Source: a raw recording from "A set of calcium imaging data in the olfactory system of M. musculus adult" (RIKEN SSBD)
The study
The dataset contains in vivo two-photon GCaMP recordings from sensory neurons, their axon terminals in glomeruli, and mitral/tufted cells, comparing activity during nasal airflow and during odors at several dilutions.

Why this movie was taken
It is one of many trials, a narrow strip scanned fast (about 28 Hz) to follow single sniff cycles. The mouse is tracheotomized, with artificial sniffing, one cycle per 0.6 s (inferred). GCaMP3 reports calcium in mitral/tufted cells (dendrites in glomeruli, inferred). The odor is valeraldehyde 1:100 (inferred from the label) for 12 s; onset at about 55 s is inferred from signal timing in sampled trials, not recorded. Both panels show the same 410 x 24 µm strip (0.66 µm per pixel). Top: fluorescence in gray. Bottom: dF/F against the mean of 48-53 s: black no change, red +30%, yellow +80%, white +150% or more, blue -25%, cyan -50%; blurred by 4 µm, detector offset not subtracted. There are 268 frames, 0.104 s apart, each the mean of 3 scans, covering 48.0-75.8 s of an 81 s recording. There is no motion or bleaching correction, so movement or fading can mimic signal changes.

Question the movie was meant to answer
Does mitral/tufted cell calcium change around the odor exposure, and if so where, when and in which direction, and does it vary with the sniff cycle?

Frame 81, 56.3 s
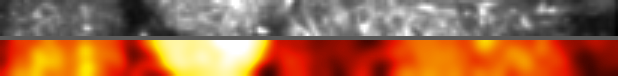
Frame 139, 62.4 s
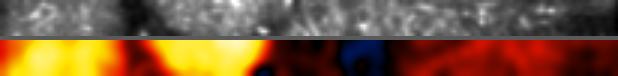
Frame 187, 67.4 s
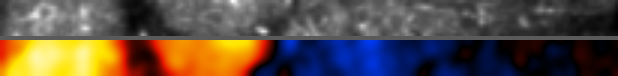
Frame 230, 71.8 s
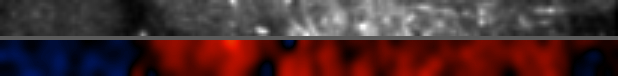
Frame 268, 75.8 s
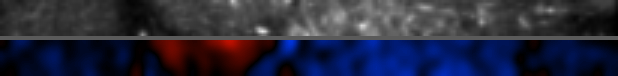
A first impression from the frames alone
After odor loss the glomerulus nearly empties, then revives as sniff-locked pulses lasting at least 7 s. The notes measured a fall from about 80% to 5% above reference by 68.1 s, then crests of 46-50% at 69.0-69.6 s that shrank to 18% by 75.6 s. The sheets agree: the glomerulus is dim at 67.8 and 68.6 s, strong again at 70.2 and 72.6 s, and weak at 75.8 s. The tufts keep cycling, so sniffing did not stop. A smoothly clearing odor would not by itself produce a gap followed by regrowth. Possible causes are an inhibitory off-response that then releases, adapted sensory axons recovering as concentration falls, recurrent excitation, or a second odor bolus from the delivery line. The earlier notes report the same fall and a smaller return in three other valeraldehyde trials.

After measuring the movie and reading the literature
After odor loss a glomerulus dips, then revives
In all four trials examined, when a 12-second smell ends, one smell-processing unit in the mouse brain shows little or no response to the next sniff although sniff-timed signals continue next door, then its responses grow again over two sniffs before fading over several seconds, for a reason these movies cannot show.

What could not be tested comes first. These movies carry no odor trace, sensory-axon recording, blank or second dilution, so the cause is open. One test also went against my first reading: a response of up to about 0.3 added to the falling signal at the first post-odor sniff would leave no measurable rise. I therefore no longer claim that the glomerulus falls silent for exactly one sniff.

Mitral/tufted cells relay smell to the brain, and their dendrites fill glomeruli, each fed by one receptor type. One glomerulus here answers valeraldehyde strongly at every artificial sniff. In movie 11 its last odor crest is 163%. The next sniff makes no separate crest and fluorescence falls to 9%; the following sniff gives 42%, the third 92%, and the pulses then shrink. The same order appears in 4 of 4 trials: rises of 0.00, 0.25-0.33 and 0.39-0.73. Growth from second to third sniff needs no decay model, appears in the separately decoded colour panel in 4 of 4, and survives decay constants of 0.3-0.6 s; it is weakest in movie 15. That the first sniff is weaker than the second holds in 4 of 4 at 0.45 s but 3 of 4 at 0.3 s. No comparable dip occurs in 17 odor-time cycles per trial. Elevated drive lasts about 7.8 s.

Could processing have made it? Frames average three scans, about 5.7 per sniff, so crest heights jitter by roughly 10%; this and the blur cannot create the regrowth. Motion is sub-pixel and complete before offset. Neighbouring tufts keep their rhythm.

What drives the revival is inferred. Its lag behind the tufts is 89-95 degrees at first, later than during odor, and falls to 52-61 in 4 of 4, as expected if fading odor drive adds to an airflow response. Desensitized input recovering while odor lingers would then explain dip and regrowth. But a second odor-driven glomerulus stops within one cycle in 3 of 4 trials and shows a tail only in movie 11. A clean-air purge followed by residual odor, or bulbar inhibition that releases, remain serious rivals; no reliable dip below baseline was found.

The nearest paper opened, PMC3578271, reports juxtaglomerular neurons responding to odor offset. What is left is narrower: an odor-driven glomerulus that dips and regrows over successive sniffs, in one field, one odor, one dilution. The source paper was unreadable and may plot it. Odor measured at the nose together with sensory-axon imaging would decide: a dip in odor means plumbing, in axons peripheral adaptation, only in mitral/tufted dendrites bulbar inhibition.

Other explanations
1. Delivery transient: clean purge, then residual odor or a second bolus from the line (about 27%). For: same timing in 4 of 4; no stimulus trace; tuft cycle amplitude slightly larger after offset (0.15-0.17 against 0.12-0.14), which could be an airflow change. Against, weakly: far glomerulus shows no second response, 4 of 4.

2. Bulbar off-inhibition that releases (about 24%). For: graded return over two sniffs. Against: the sign of the drive at the first sniff depends on tau (positive in 4 of 4 at 0.3, negative in 4 of 4 at 0.6), so no inhibition below baseline is shown; fitted decay ends near zero in 3 of 4, -0.22 +/- 0.06 in movie 11; tufts not suppressed. It also needs something to power the revival.

3. Recurrent afterimage without residual odor (about 5%). For: lasts seconds. Against: stays pulsed by each sniff.

4. Movement, focus, bleaching, indicator kinetics or averaging (about 2%). Shift is complete before offset. Indicator decay can hide a modest first response but cannot make the third sniff exceed the second.

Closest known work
Nearest opened: PMC3578271 (passages): some juxtaglomerular neurons respond with calcium rises to odor offset, verified with three durations. Same: offset-locked rise around a glomerulus. Left as new: a glomerulus already driven by the odor that dips at offset and regrows sniff by sniff.

- PMC6397952 (passages): some mitral/tufted cells report concentration decrements between sniffs; adaptation discussed. Differs: spikes, concentration steps, no dip-and-regrowth in the passages read.
- PMC8059884 (passages): glutamate drive onto mitral/tufted dendrites sometimes returns slowly after offset. Same: prolonged tail. Differs: no dip described.
- PMC6882960 (passages): inhibition then rebound after odor in anterior olfactory nucleus. Differs: cells inhibited during odor, other area.
- PMC3610170 (passages): apparent offset responses in awake mice follow sniff bursts. Here the sniff rhythm was steady.
- PMC5719977 (opened), PMC4585128 (opened), PMC7335155 (opened), PMC6597857 (passages): no offset dip-and-regrowth in the passages searched.
- Patterson, Lagier and Carleton, PNAS 2013 (odor afterimage): memory only, not found.

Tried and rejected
- My earlier claim of exactly one fully skipped sniff: withdrawn. Injected pulses up to 0.30 leave no measured rise, and at tau 0.3 movie 13 does not separate 1st from 2nd sniff.
- Far glomerulus as evidence of lingering odor: holds in 1 of 4 trials once its windows are aligned.
- Active inhibition below baseline: sign depends on tau. Not claimed.
- Drift or focus: sub-pixel, complete before offset. Rejected.
- Stopped sniffing: tuft rise 0.26-0.33 at the first sniff. Rejected.
- Matching bump at the third sniff in tufts and right region: recurred every fourth sniff from frame-count aliasing. Interpolated cycles still show a small sustained increase after offset there, not a gap-and-regrowth of this size.
- ROI choice: left, right and core agree. In trials other than 11, some bottom-row blocks show no mean increase from gap to revival.
- Revival shrinking with trial number: revival/odor ratio 0.45, 0.30, 0.20, 0.28 for 11, 13, 14, 15; not monotonic.

